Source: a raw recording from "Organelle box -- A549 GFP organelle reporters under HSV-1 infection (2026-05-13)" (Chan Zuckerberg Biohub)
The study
Live A549 human lung adenocarcinoma cells, each well carrying one of eight GFP-tagged organelle markers, were left uninfected or infected with mCherry-tagged herpes simplex virus 1 (HSV-1) at MOI 3 and imaged on a spinning-disk confocal every 3 h.

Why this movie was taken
It is one of 15 infected fields with this marker (well B4); 9 uninfected fields (well A4) are the control. The collection follows organelles during infection; nobody chose this field for what it shows. Four panels of one field: top left, GFP-tagged VPS35 (retromer / endosomes), maximum projection that may not span the cells' whole depth; top right, label-free phase reconstructed from brightfield, one plane; bottom left, the virus's mCherry, which fills infected cells, one plane; bottom right, Hoechst (DNA), one plane. 8 frames, at 0, 3, 6, 9, 12, 15, 18 and 21 h after virus was added; 0.352 µm per pixel. Contrast is fixed, fluorescence has gamma 0.7 and the brightest parts can saturate. Bleaching, drift and focus are uncorrected. Cells can move, divide or detach unseen between frames, and fields of one well may overlap.

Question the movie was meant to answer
Do the VPS35 signal, cell shape, nuclei and viral mCherry change over 21 h after virus is added, and if so when and in which cells?

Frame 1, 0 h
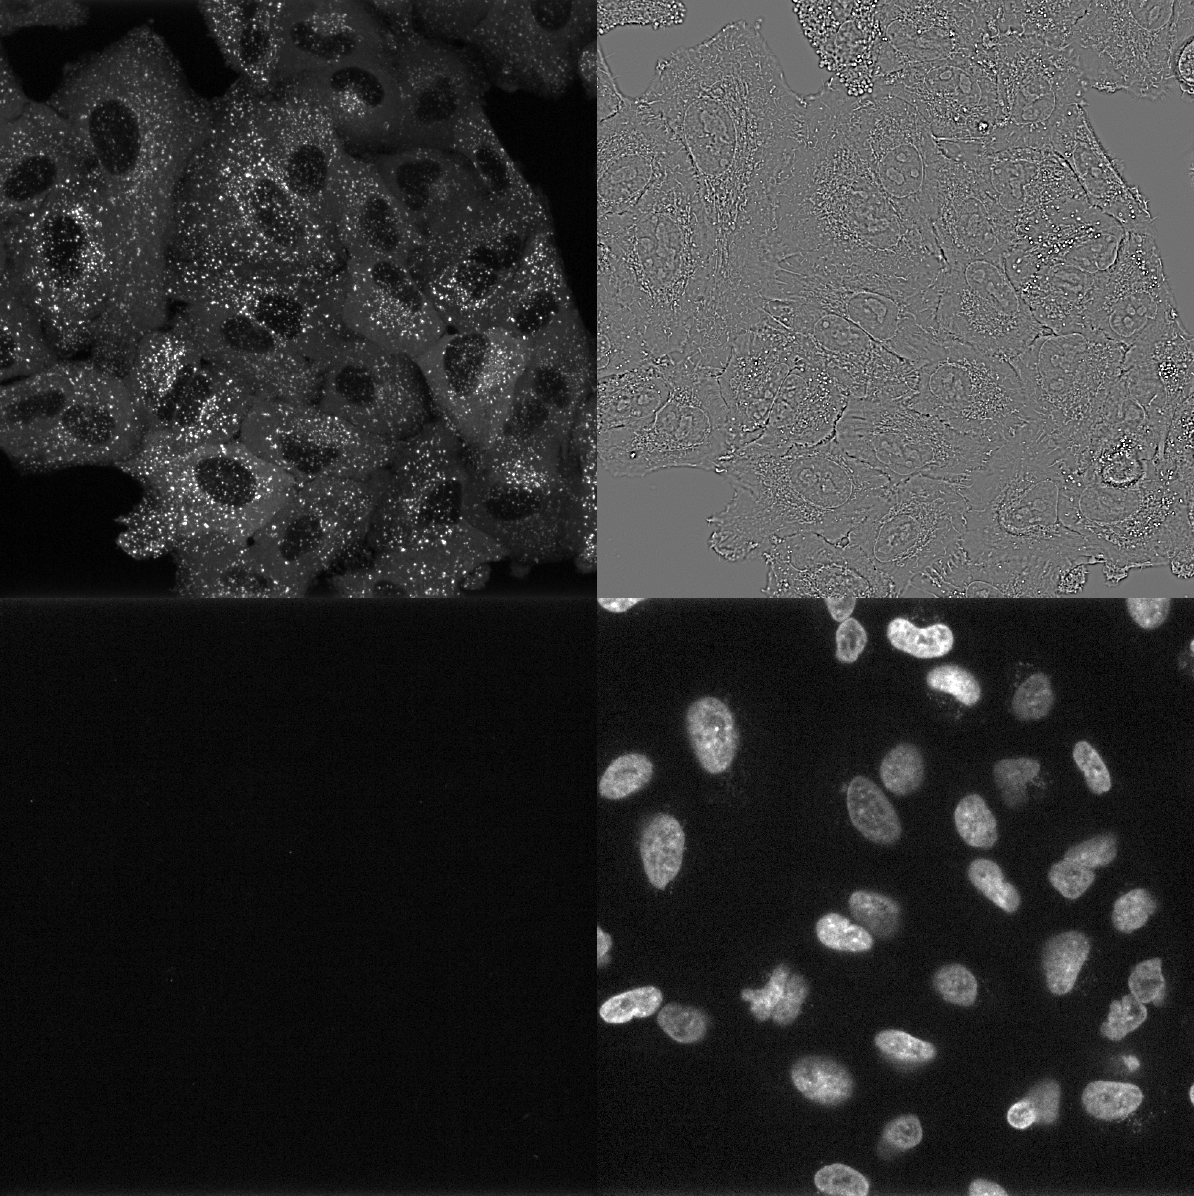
These A549 cells, a human lung adenocarcinoma line, form a flat epithelial sheet with open edges, and each cell sorts cargo through endosomes. VPS35 is the core of retromer, which is recruited from the cytosol onto endosomal membranes and helps return receptors to the trans-Golgi network or plasma membrane rather than letting them go to lysosomes. Here VPS35 marks many discrete puncta over a diffuse cytosolic pool and is excluded from nuclei. In many cells the puncta cluster beside the nucleus, as expected where endosomes gather near the microtubule-organizing centre, while others reach the periphery. Brightness and puncta density differ between neighbours, so each cell is best compared with itself.

The experiment asks how this system changes as HSV-1 enters, delivers its genome to the nucleus and redirects gene expression, known from other work to remodel chromatin, membranes and cell shape. Viral mCherry is absent at 0 h, as expected before viral genes are expressed; it cannot show which cells have taken up virus. Cells are spread and in contact, and most nuclei are smooth ovals with textured chromatin. A few are lobed, and one rounded body containing a small, bright DNA fragment is probably a dying cell, so these irregularities predate any viral effect.

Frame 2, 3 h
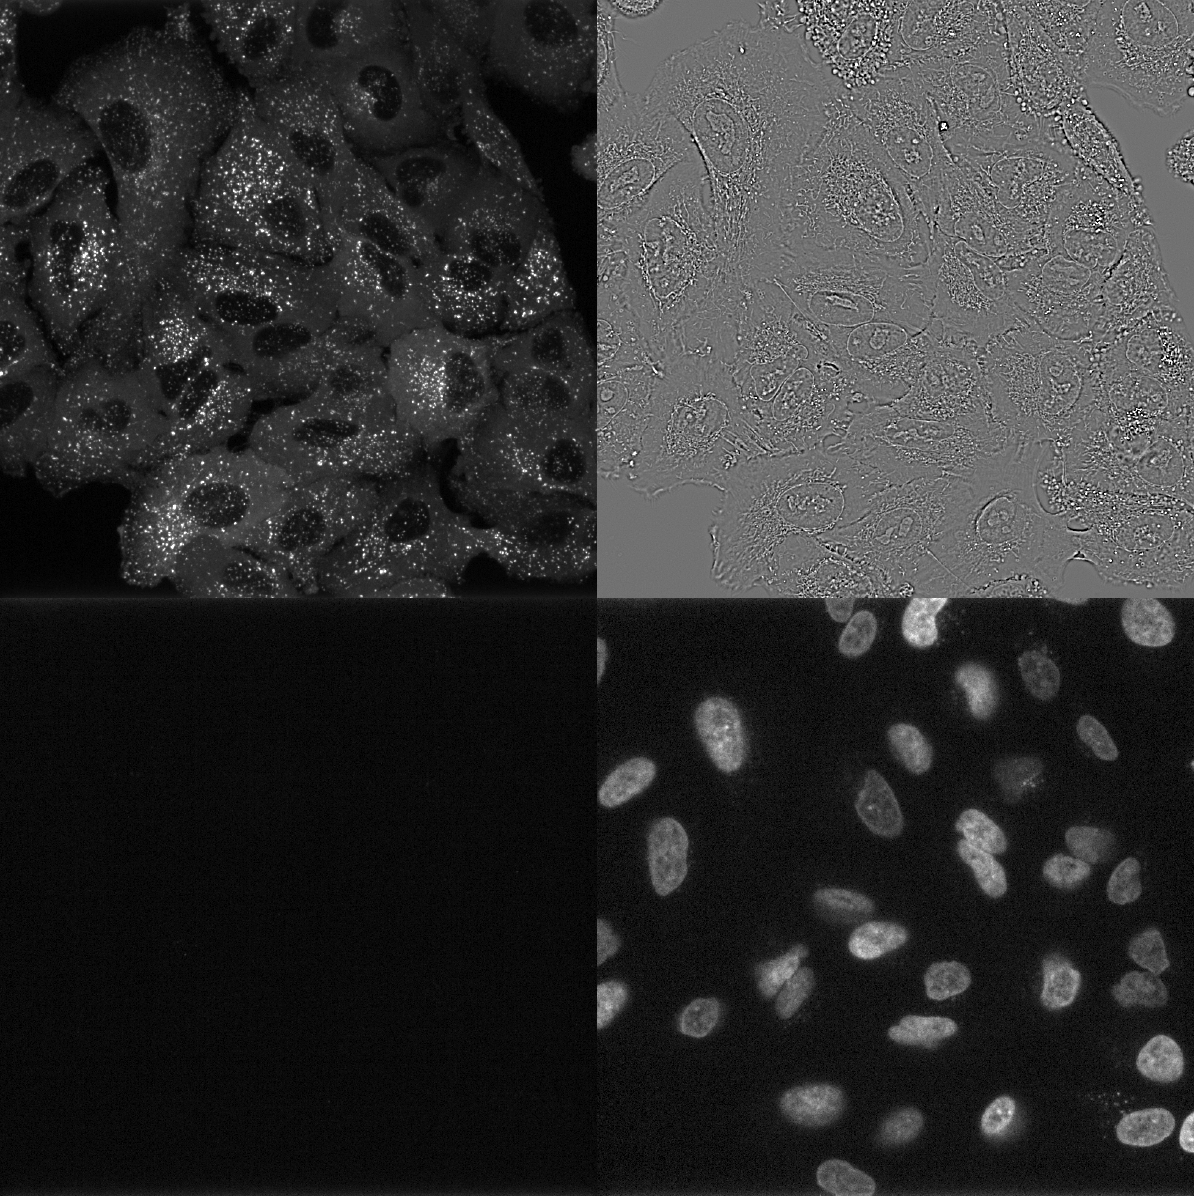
At 3 h the sheet is still mostly remodelling itself by cell movement, and no cell shows viral mCherry. HSV-1 may already have entered and begun immediate-early expression, as is known by this time in other work, but the reporter has not accumulated to a detectable level.

Retromer remains on endosomes: VPS35 is still punctate and excluded from nuclei, with no general dispersal into the cytosol. In the central large cell and one toward the right, puncta gather more tightly beside the nucleus, probably as the cells draw in and their endosomes move with the microtubule array. Narrow gaps have opened between some neighbours, which ordinary migration or early loss of adhesion could explain.

Most nuclei stay oval, and a few show a brighter DNA rim or a crease. Hoechst is generally weaker, but bleaching or focus could cause this. One nucleus called lobed earlier now resolves as two abutting nuclei, so it was probably an overlap. The rounded, probably dying body is no longer visible.

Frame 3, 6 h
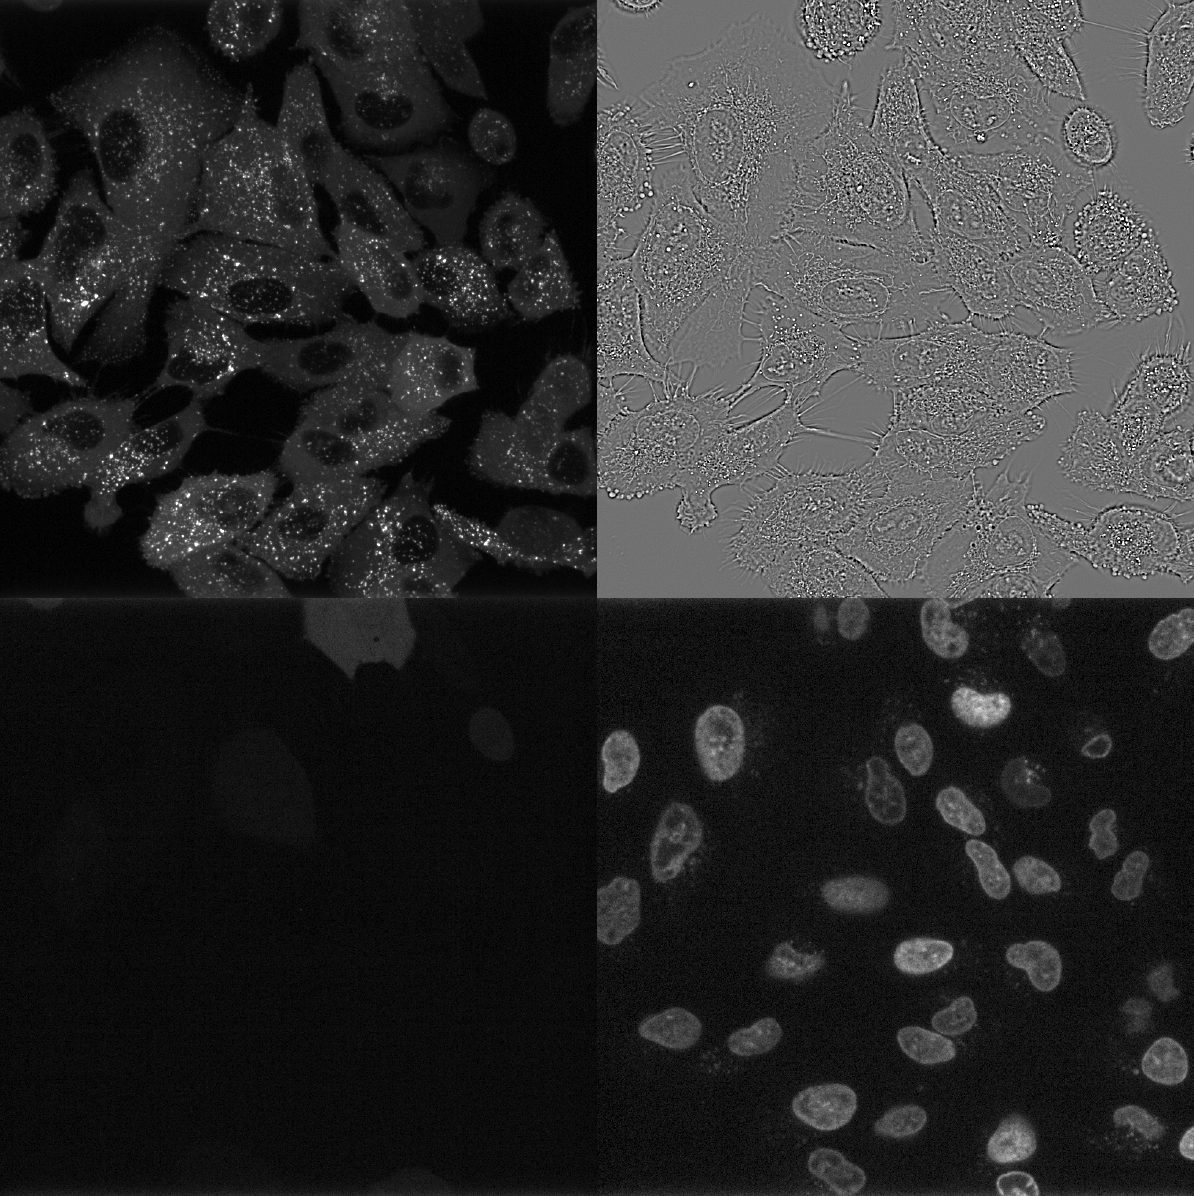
Viral gene expression is now detectable, but cells are out of step. mCherry is clearest in a spread cell at the top edge and next in a cell cut by the bottom edge, weaker in a small rounded cell near the upper right and the central large cell, and barely above background in the left-hand cell. Differences in genome dose or in when infection began probably explain the spread.

Chromatin changes in some of these cells. The bottom-edge nucleus has a sharp DNA rim around a cleared interior, the rounded cell's nucleus has shrunk from a filled oval to a rim, and the left-hand nucleus has dark interior areas with DNA at its edge. This fits viral replication compartments pushing host chromatin outward, known from other work (PMC6832731), though neither compartments nor viral DNA are labelled.

The sheet has pulled apart, leaving retraction fibres between cells. Many mCherry-negative cells also retract. Uninfected cells spread further over the same hours, so infection probably drives this, either below mCherry detection or through signals from neighbours. VPS35 remains punctate, so retromer is still on endosomes; the central cell's perinuclear cluster has scattered, reversing its earlier gathering.

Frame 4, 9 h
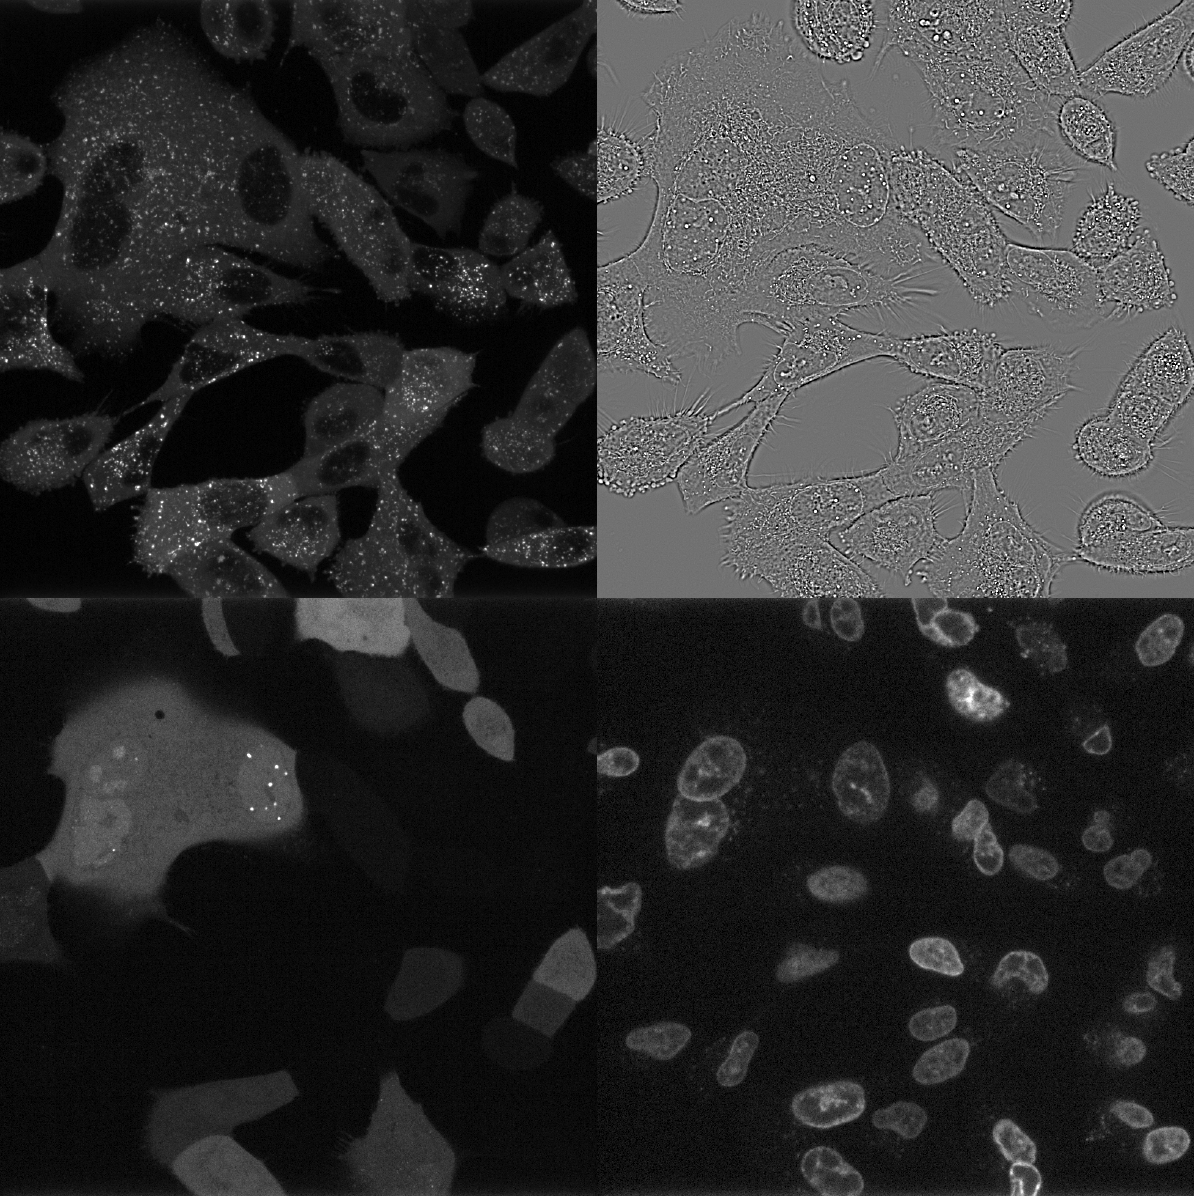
The infection has entered a membrane-fusing phase, at several places. The large upper-left cell, the left-hand cell and the central cell now form one syncytium: three nuclei share continuous cytoplasm and even mCherry, clearly detectable at 6 h only in the central cell. To its right, three further cells, separate and mCherry-negative at 6 h, have become one elongated body with three nuclei and uniform faint mCherry. The bottom-edge cell has merged with its neighbour, mCherry-negative at 6 h; their nuclei now lie in equally bright cytoplasm. HSV-1 glycoproteins (gB, gD, gH/gL) reaching the plasma membrane probably drove this, so mCherry no longer tells which partner was infected first.

In the large syncytium, mCherry forms bright specks in one nucleus and broader patches in the other two, perhaps because the nuclei are at different stages of infection. VPS35 puncta there are finer and dispersed, consistent with mixed contents. Across the field, puncta hold about 13% of VPS35 signal, down from 18% at 0 h, while uninfected cells keep their share, so some retromer may be leaving endosomes.

Elsewhere, mCherry has risen at the top edge and appeared at the right. Sharp steps there, and at the large syncytium's right border, argue that those neighbours have not fused. Some weakly positive cells already have chromatin pushed to the nuclear edge, while many central cells remain negative.

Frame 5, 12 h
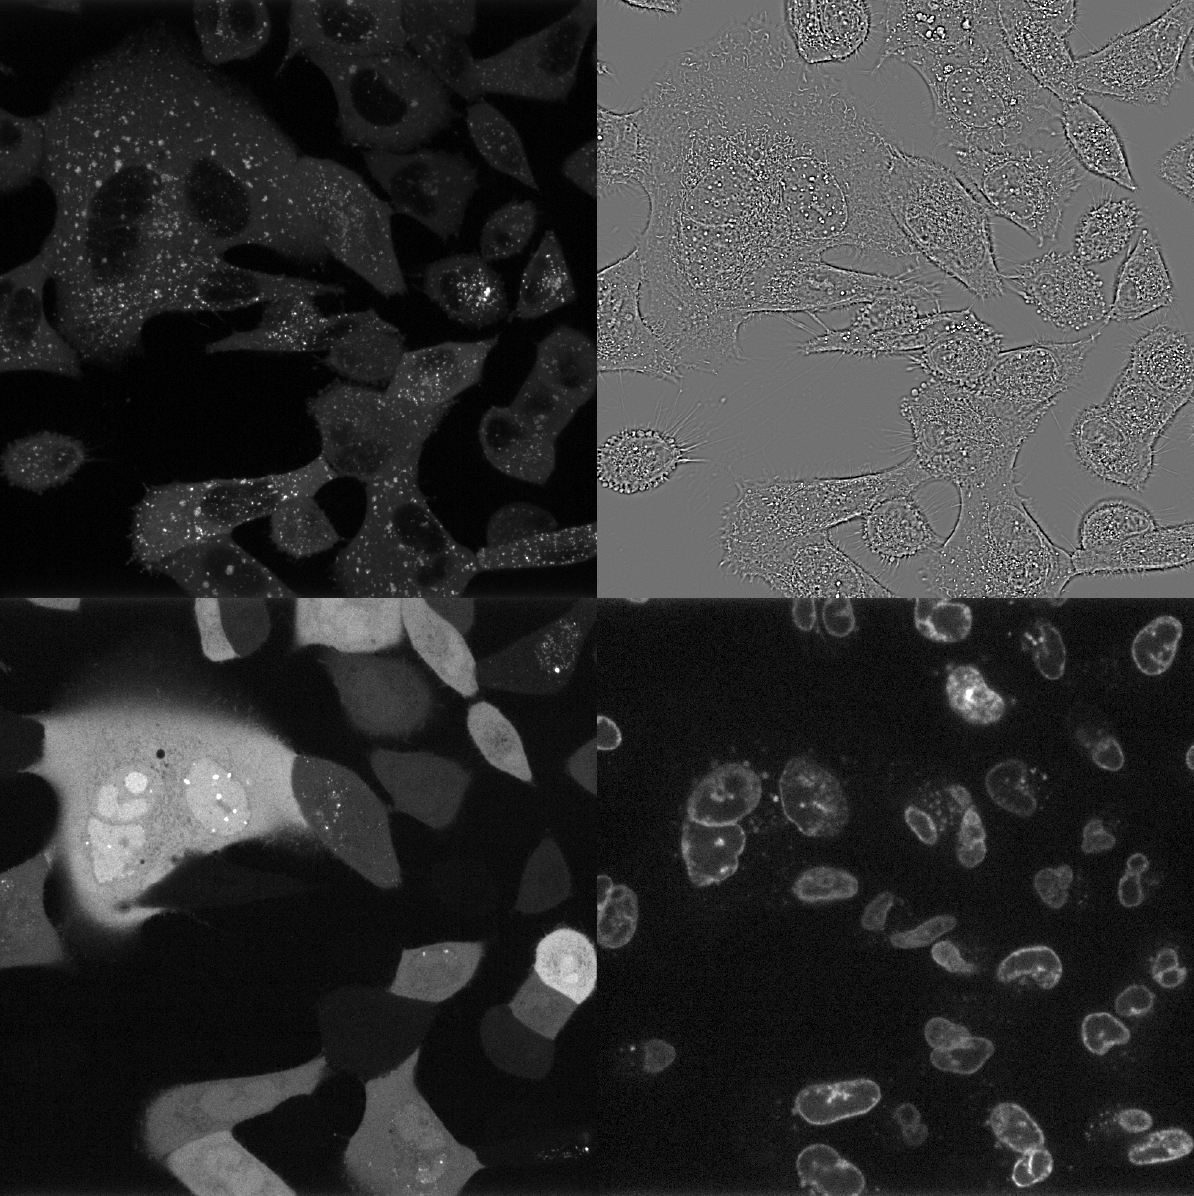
Infection is advancing in most cells, at very different rates. In the syncytium mCherry rises sharply, and in its two left nuclei the mCherry patches have expanded and run together while Hoechst is left mainly at the rim and in a few clumps. That strengthens the case for growing, coalescing replication compartments. mCherry now also fills the third nucleus above the level of the cytoplasm, with discrete specks on top, and that nucleus has moved toward the other two, probably pulled by the shared cytoskeleton.

The three-nucleus body on the syncytium's right has brightened and gained mCherry specks; the sharp step between them shows no free mixing of cytoplasm. The spindle-shaped cell below the syncytium is now faintly positive. Two lower-central cells with separate outlines at 9 h now appear as one body, its two nuclei touching in evenly dim mCherry, so they have probably fused. In the weakly positive cell at the upper right, specks lie over the nucleus, perhaps early viral assembly sites.

Retromer remains on endosomes, but the syncytium's fine VPS35 puncta have become coarser, suggesting endosome enlargement or clustering. A cell to its right instead gathers them into one tight cluster. Retraction leaves a wide gap and an isolated, still mCherry-negative cell at the lower left.

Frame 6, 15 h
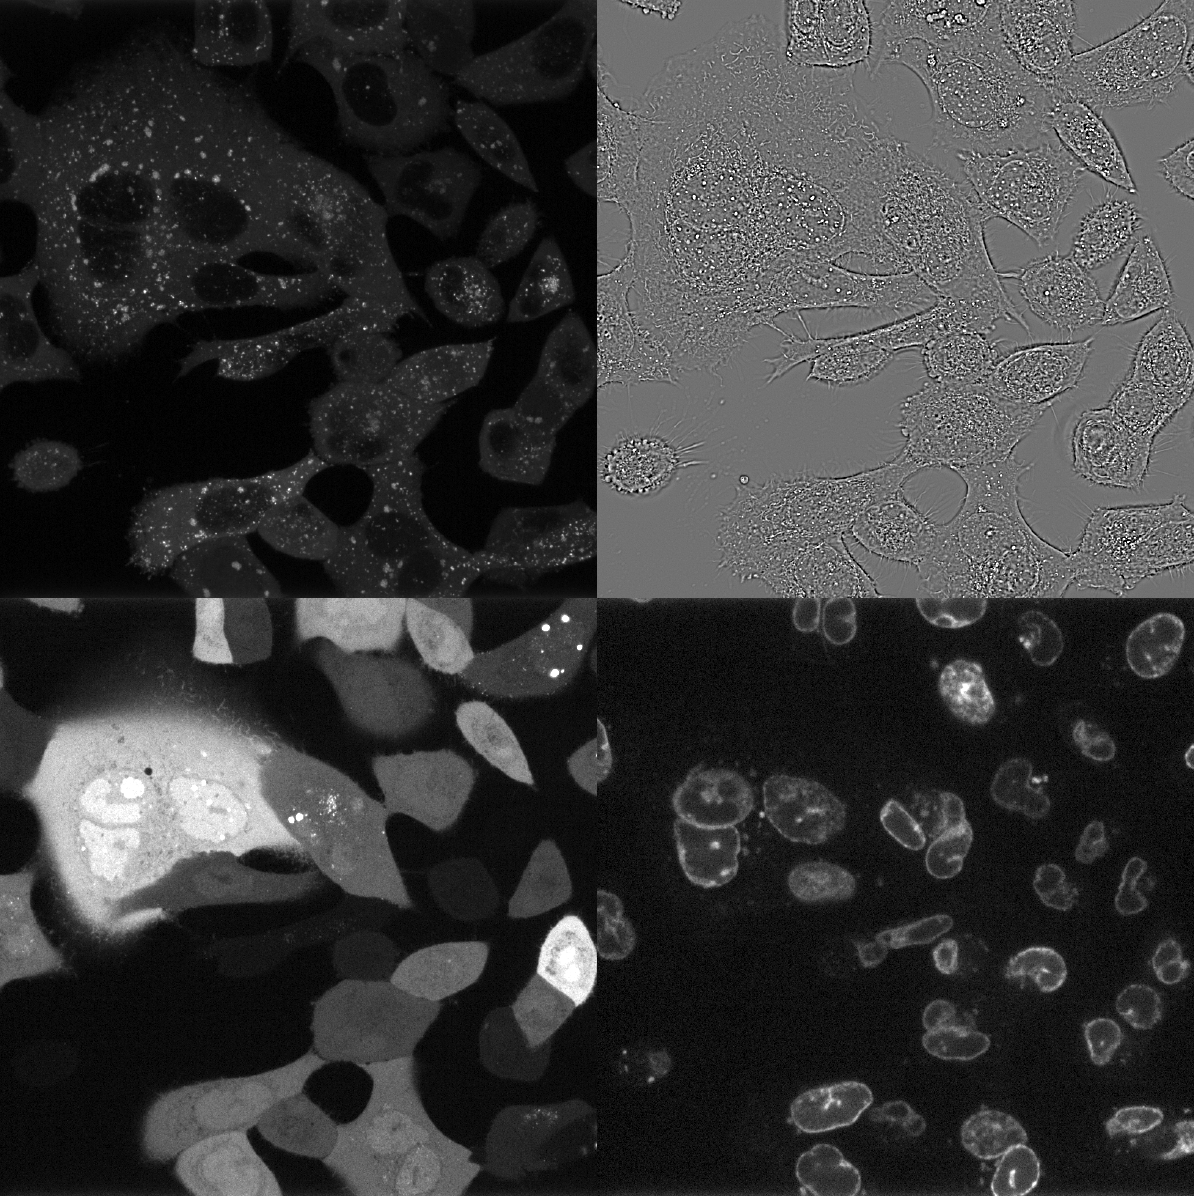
Infection keeps spreading through late-expressing cells as the syncytium matures. In its third nucleus the bright specks have faded into the mCherry that already filled most of the interior. Its DNA stays granular and only partly rimmed, so it resembles its partners in viral protein more than in chromatin. This fits expanding replication compartments that have displaced less host DNA there, though viral DNA itself is unlabelled.

The spindle-shaped cell under the syncytium has brightened about fourfold and shows a nuclear mCherry signal, the large lower-central cell has also brightened, and the isolated lower-left cell is barely detectable. The syncytium's right-hand neighbour is still separated by a sharp step. Its mCherry specks cluster beside its nuclei, with two large bodies near the border, and the upper-right cell has fewer, larger bodies. Merging of viral protein assemblies or aggregation could explain both.

Retromer stays punctate. In the syncytium some VPS35 forms elongated patches along the left nuclei, while the tight cluster noted at 12 h has loosened, so that gathering was reversible. Retraction is not uniform either: the small rounded cell near the bottom has respread against its neighbours while becoming mCherry-positive.

